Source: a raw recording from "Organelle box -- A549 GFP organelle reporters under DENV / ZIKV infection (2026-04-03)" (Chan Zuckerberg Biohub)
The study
Live human A549 lung adenocarcinoma cells, each well carrying one GFP-tagged organelle marker, were imaged in 3D every 6 h on a spinning-disk confocal, either uninfected or infected with dengue or Zika virus. The collection allows organelles to be compared across these conditions over time.

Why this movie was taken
It is one of nine fields from dengue well C2 with this marker; fields of one well may overlap and are not independent replicates. Left: GFP-tagged NCLN, a marker for endoplasmic reticulum, as a maximum projection that may not span the whole cell depth, reduced in size, gamma 0.7, fixed contrast; the brightest parts can saturate. Right: label-free phase of the same field, one plane, reconstructed from brightfield. Four frames, at 0, 6, 12 and 18 h after the first; filming began a few hours after virus was added, at an unstated dose. 0.352 µm per pixel. No channel reports which cells are infected. No correction for bleaching, drift or focus was added. Cells can move, divide or detach unseen between frames.

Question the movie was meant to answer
In a well given dengue virus, do the level and distribution of the ER marker, and the shape and number of the cells, change over 18 h, and if so in which cells?

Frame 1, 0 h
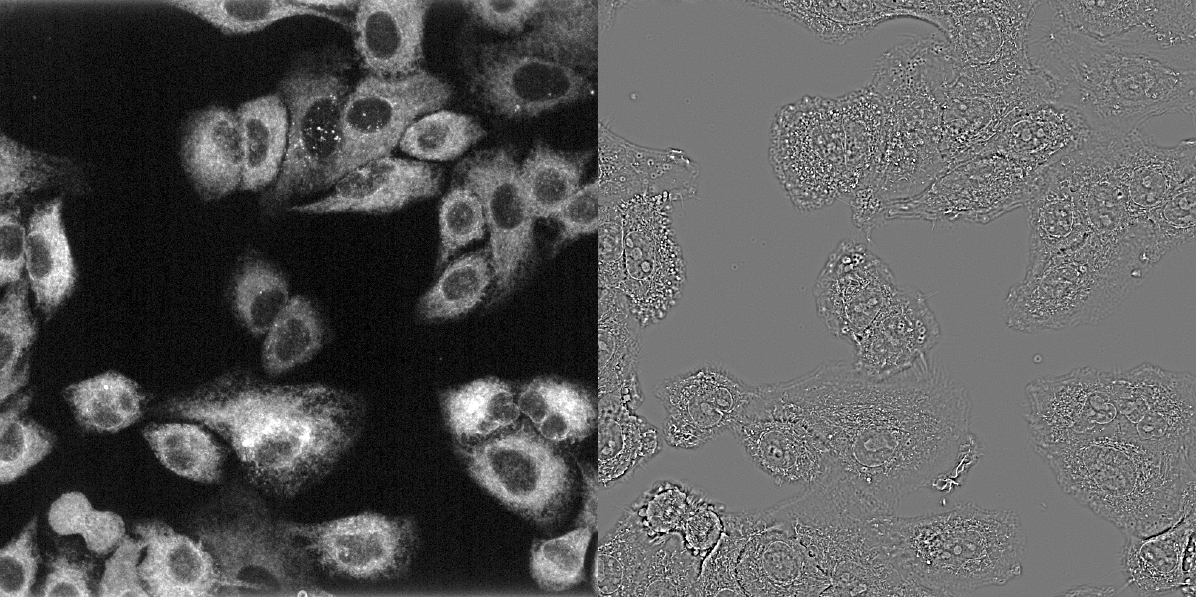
These A549 lung epithelial cells carry GFP on nicalin (NCLN), a membrane protein of the endoplasmic reticulum. In other work, nicalin joins TMEM147 and NOMO in a complex at the Sec61 translocon that is thought to help insert proteins spanning the membrane many times (PMC7505659). Dengue depends on this same organelle: its genome is translated there into one polyprotein threaded through the ER membrane, its RNA is copied in pockets of that membrane, and new particles bud into the lumen. The experiment asks whether that takeover alters the marker's level or layout, and whether cells change shape or die.

A few hours after virus addition, the cells still look largely healthy, attached in spread islands with open space between them. In most, NCLN fills the cytoplasm around a smooth nucleus, outlining the envelope and weakening over the interior, as expected for ER continuous with it. Two cells already differ: side by side above a large cell with a smooth oval nucleus, they pack bright NCLN against one side of lobed or divided nuclei. One broad cell elsewhere concentrates it beside the nucleus and thins to a lacy network at its flatter edge. A few cells carry bright puncta, possibly lysosomal or autofluorescent, and a rounded, dumbbell-shaped pair is probably finishing division. Uninfected wells of this experiment also contain lobed nuclei with ER on one side, less densely packed, so none of this identifies infected cells; it is the baseline for later change.

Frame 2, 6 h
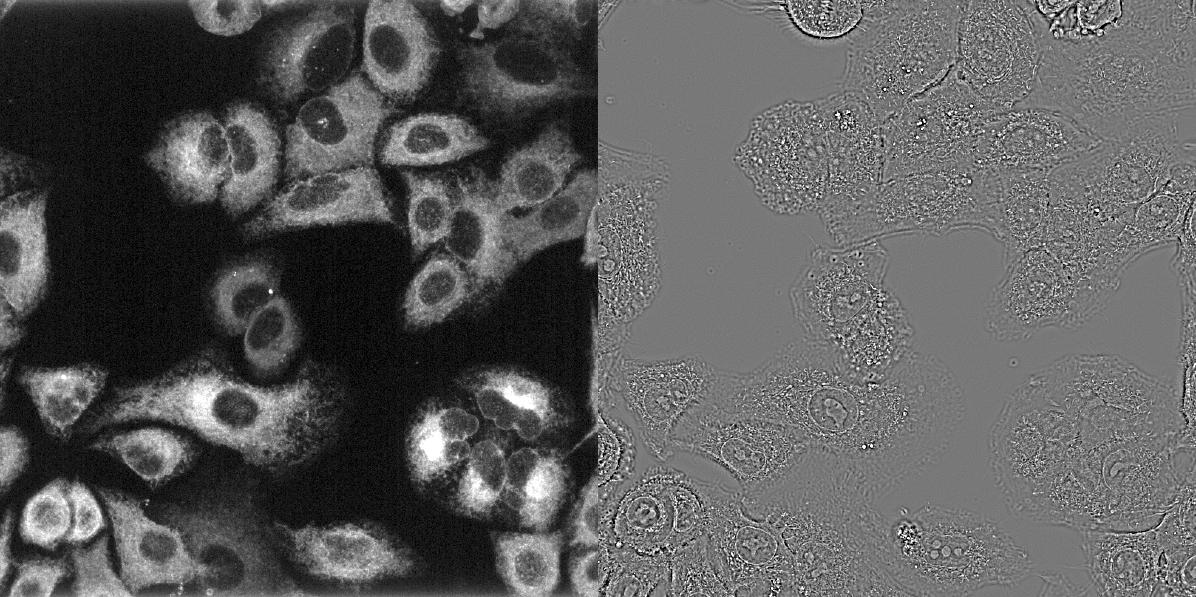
The packed ER layout that two upper cells of this cluster already had at 0 h now occupies four touching cells. Those two still press dense NCLN against lobed nuclei, with a somewhat tighter, brighter core. The new change is below them: the large cell with the smooth oval nucleus seems to have been replaced by two cells, probably through an unseen division, and each holds a dense mass beside a displaced nucleus. Together the two carry roughly 30% more marker than the one cell did over about 10% more area, as growth before division could give, so packing explains most of the local brightening; the brightest parts saturate. In other work, Zika and dengue gather ER into large perinuclear replication compartments, rising from about 16 h after infection for Zika (PMC10754076). Dengue could explain these masses, but those seen a few hours after virus was added look early for it; faulty mitosis or cell thickening could too.

A dim flat cell in the upper island also shifts its ER. At 0 h NCLN ringed its nucleus almost evenly; now the richest side has about four times the signal of the poorest, although its nucleus is still a smooth oval.

Most other cells keep spread ER, including the dim central pair and the broad cell with its lacy edge. The former dumbbell is now two adjoining cells whose nuclei exclude NCLN, supporting completed division. At the upper edge, a rounded cell may be entering mitosis or detaching, while a blebbed group suggests possible death.

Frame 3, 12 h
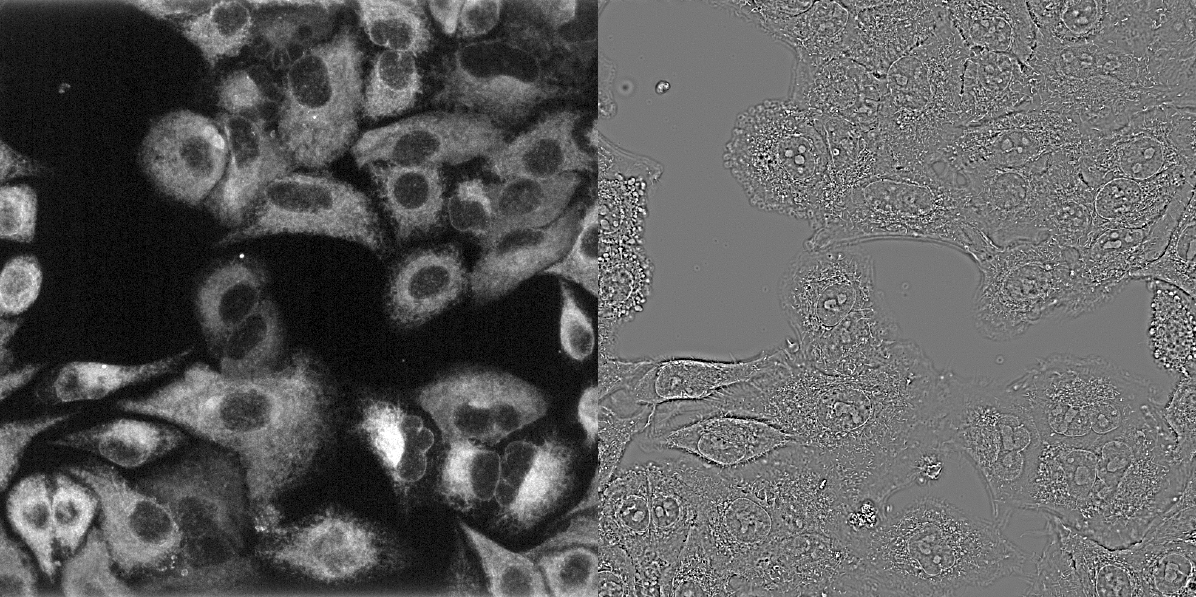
Over these six hours the cluster's cells diverge, so their ER rearrangement is not a single one-way process. The upper cell, if it is the same one, has let most of its dense NCLN mass spread through a broad, evenly filled cytoplasm, leaving a small bright patch in the notch of its lobed nucleus. Its total marker stays about the same while the area it fills grows by roughly a quarter, so this is mainly redistribution, though saturation at 6 h leaves that earlier total a minimum. Phase still shows its granular organelles gathered beside the nucleus, so the marker spread without them. The left and two lower cells keep their masses pressed against lobed or flattened nuclei, and phase shows thin cytoplasm extending beyond the mass, so the ER is unevenly packed within attached cells rather than concentrated by rounding. The lower two hold theirs on opposite outer sides, as sisters from an abnormal division might.

Outside the cluster, packing is spreading or becoming clearer. In the dim flat cell of the upper island the ER is now a dense wedge, and the nucleus, still oval at 6 h, is indented where the wedge presses. At least two more upper-island cells hold compact NCLN beside a nucleus in otherwise ER-poor cytoplasm; their histories are unclear. Progressive change here suits infection better than the upper cluster cell's reversal, but neither identifies virus.

The broad cell's marker has evened out and its lacy margin filled in, while most other cells keep ordinary ER. The upper-edge rounded and blebbed cells are no longer evident; their fate is unseen. New granular bodies lower down are probably cell remnants, but most cells remain attached.

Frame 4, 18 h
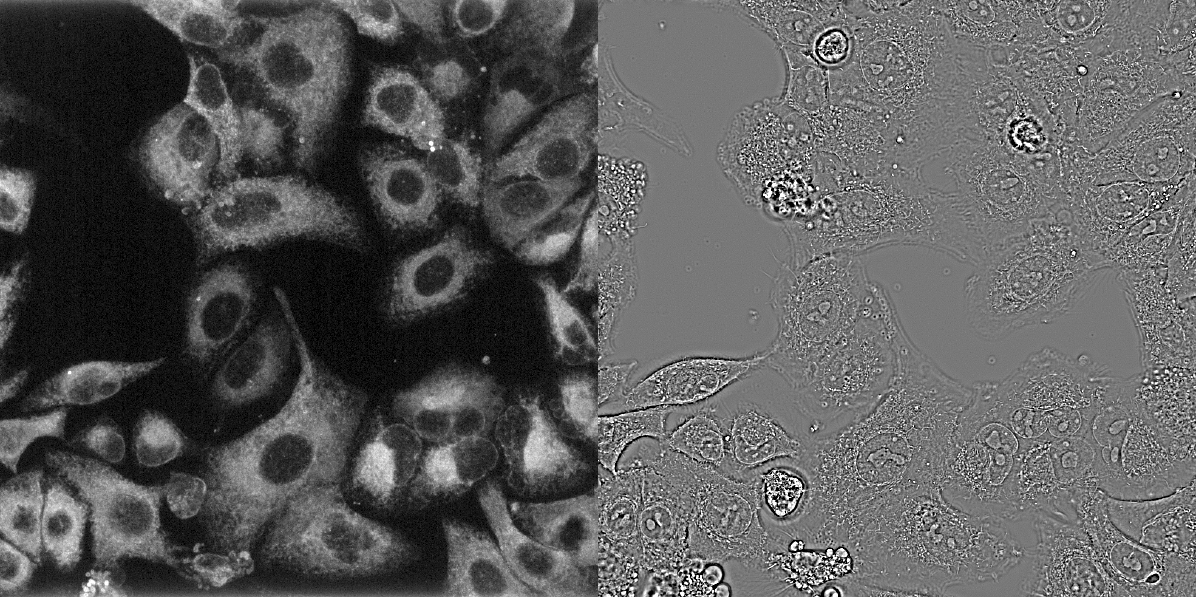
ER packing is now scattered across the field, not restricted to the first cluster. The dim flat cell of the upper island has gathered NCLN into a compact mass, and its nucleus, smooth at 6 h and indented at 12 h, now looks lobed. This cell packed its ER before its nucleus deformed, so ER crowding may have shaped the nucleus. Several other upper-island cells hold similar rounded masses amid ER-poor cytoplasm, and two small adjoining cells farther left, possibly new daughters, press theirs against one side of the nucleus. Such spread fits perinuclear flavivirus compartments in other work (PMC10754076), without proving infection.

The cluster survives another six hours without obvious collapse, though its masses are dimmer. The left cell's several nuclear lobes have given way to a smoother, indented outline. One lower cell's mass stays pressed against a large nucleus, while the other has moved away with its own. The upper cell, evenly filled at 12 h, has regathered NCLN slightly beside two nuclei or nuclear lobes, without becoming brighter at its peak and with about a quarter less marker in all. Faulty division remains possible here.

Cell loss is clearer: phase shows about six rounded, granular or blebbed bodies, scattered rather than centred on the cluster. The large dim cell lower down is no longer recognisable; a small rounded body nearby may be its remnant. Such bodies also increase in two other fields of this well and one Zika field, but not in a field from each of two uninfected wells, which favours virus-related death over ordinary turnover.

Many cells still have ordinary spread ER. The broad cell has moved away from the now-separated central pair, probably trailing its thin process.

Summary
NCLN marks the ER, a membrane network continuous with the nuclear envelope where cells make membrane and secreted proteins. Dengue is known to use it for translation, genome replication and budding. At 0 h most A549 cells spread their ER around smooth nuclei, but two touching cells already packed NCLN against lobed nuclei. By 6 h the large cell below them had apparently been replaced by two, which packed theirs as well. At 12 h one upper cell, if correctly followed, had spread its mass while the others kept theirs, and at 18 h it had slightly regathered it. Outside this cluster, a dim cell of the upper island moved its ER from an even ring (0 h) to one side (6 h), then its nucleus became indented (12 h) and lobed (18 h); more scattered cells held compact masses at 12 and 18 h. Other cells kept ordinary ER, and the early dumbbell pair became two adjoining cells. Rounded or blebbed cells appeared at 6 h, granular bodies at 12 h, and about six scattered bodies at 18 h.

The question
Partly. ER distribution changed in the lower cluster cells (6 h) and in a growing number of scattered cells (6 to 18 h), while the two upper cluster cells were already altered at the start. The marker's level did not rise across the field: typical cell brightness fell by about 15% over 18 h, but it also fell by about 19% in one uninfected field and 3% in another, so bleaching or ordinary variation could explain it. Local bright masses mostly reflect packing, with saturation and thickness limiting any claim of more protein. Lobed nuclei with one-sided ER also occur in uninfected wells, but compact masses in ER-poor cytoplasm were not evident in the two uninfected fields compared. Dying-looking bodies rose late here, in two other fields of this well and in one Zika field, but not in those uninfected fields. That supports virus-related death, though fields of one well are not independent. Probable divisions added cells and movement across the edge prevents a net count. The movie cannot say which cells are infected.

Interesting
First, the dim cell of the upper island packed its ER while its nucleus was still oval (6 h), and the nucleus deformed afterwards (12 to 18 h). Pressure from a growing viral membrane mass is possible; a crowded centrosomal region or an unseen division are alternatives. Confidence is moderate for the order, low for the cause. Imaging every 10 minutes with a DNA label and a live infection reporter, then dsRNA or NS3 staining and electron microscopy, would separate them.

Second, the upper cluster cell spread its NCLN while its granular organelles stayed beside the nucleus (12 h). The total signal was nearly unchanged, so the ER membrane or its marker redistributed, unless a neighbour was mistaken for it. Confidence is low to moderate. Frequent imaging with a second ER marker and a mitochondrial marker would test it.

Third, the cluster with the most altered ER survived while bodies accumulated elsewhere (18 h). ER packing may not predict early death, or the dying cells may have packed theirs unseen between frames. Confidence is low to moderate. Frequent imaging with a caspase reporter and a live infection reporter, across independent wells, would test this.

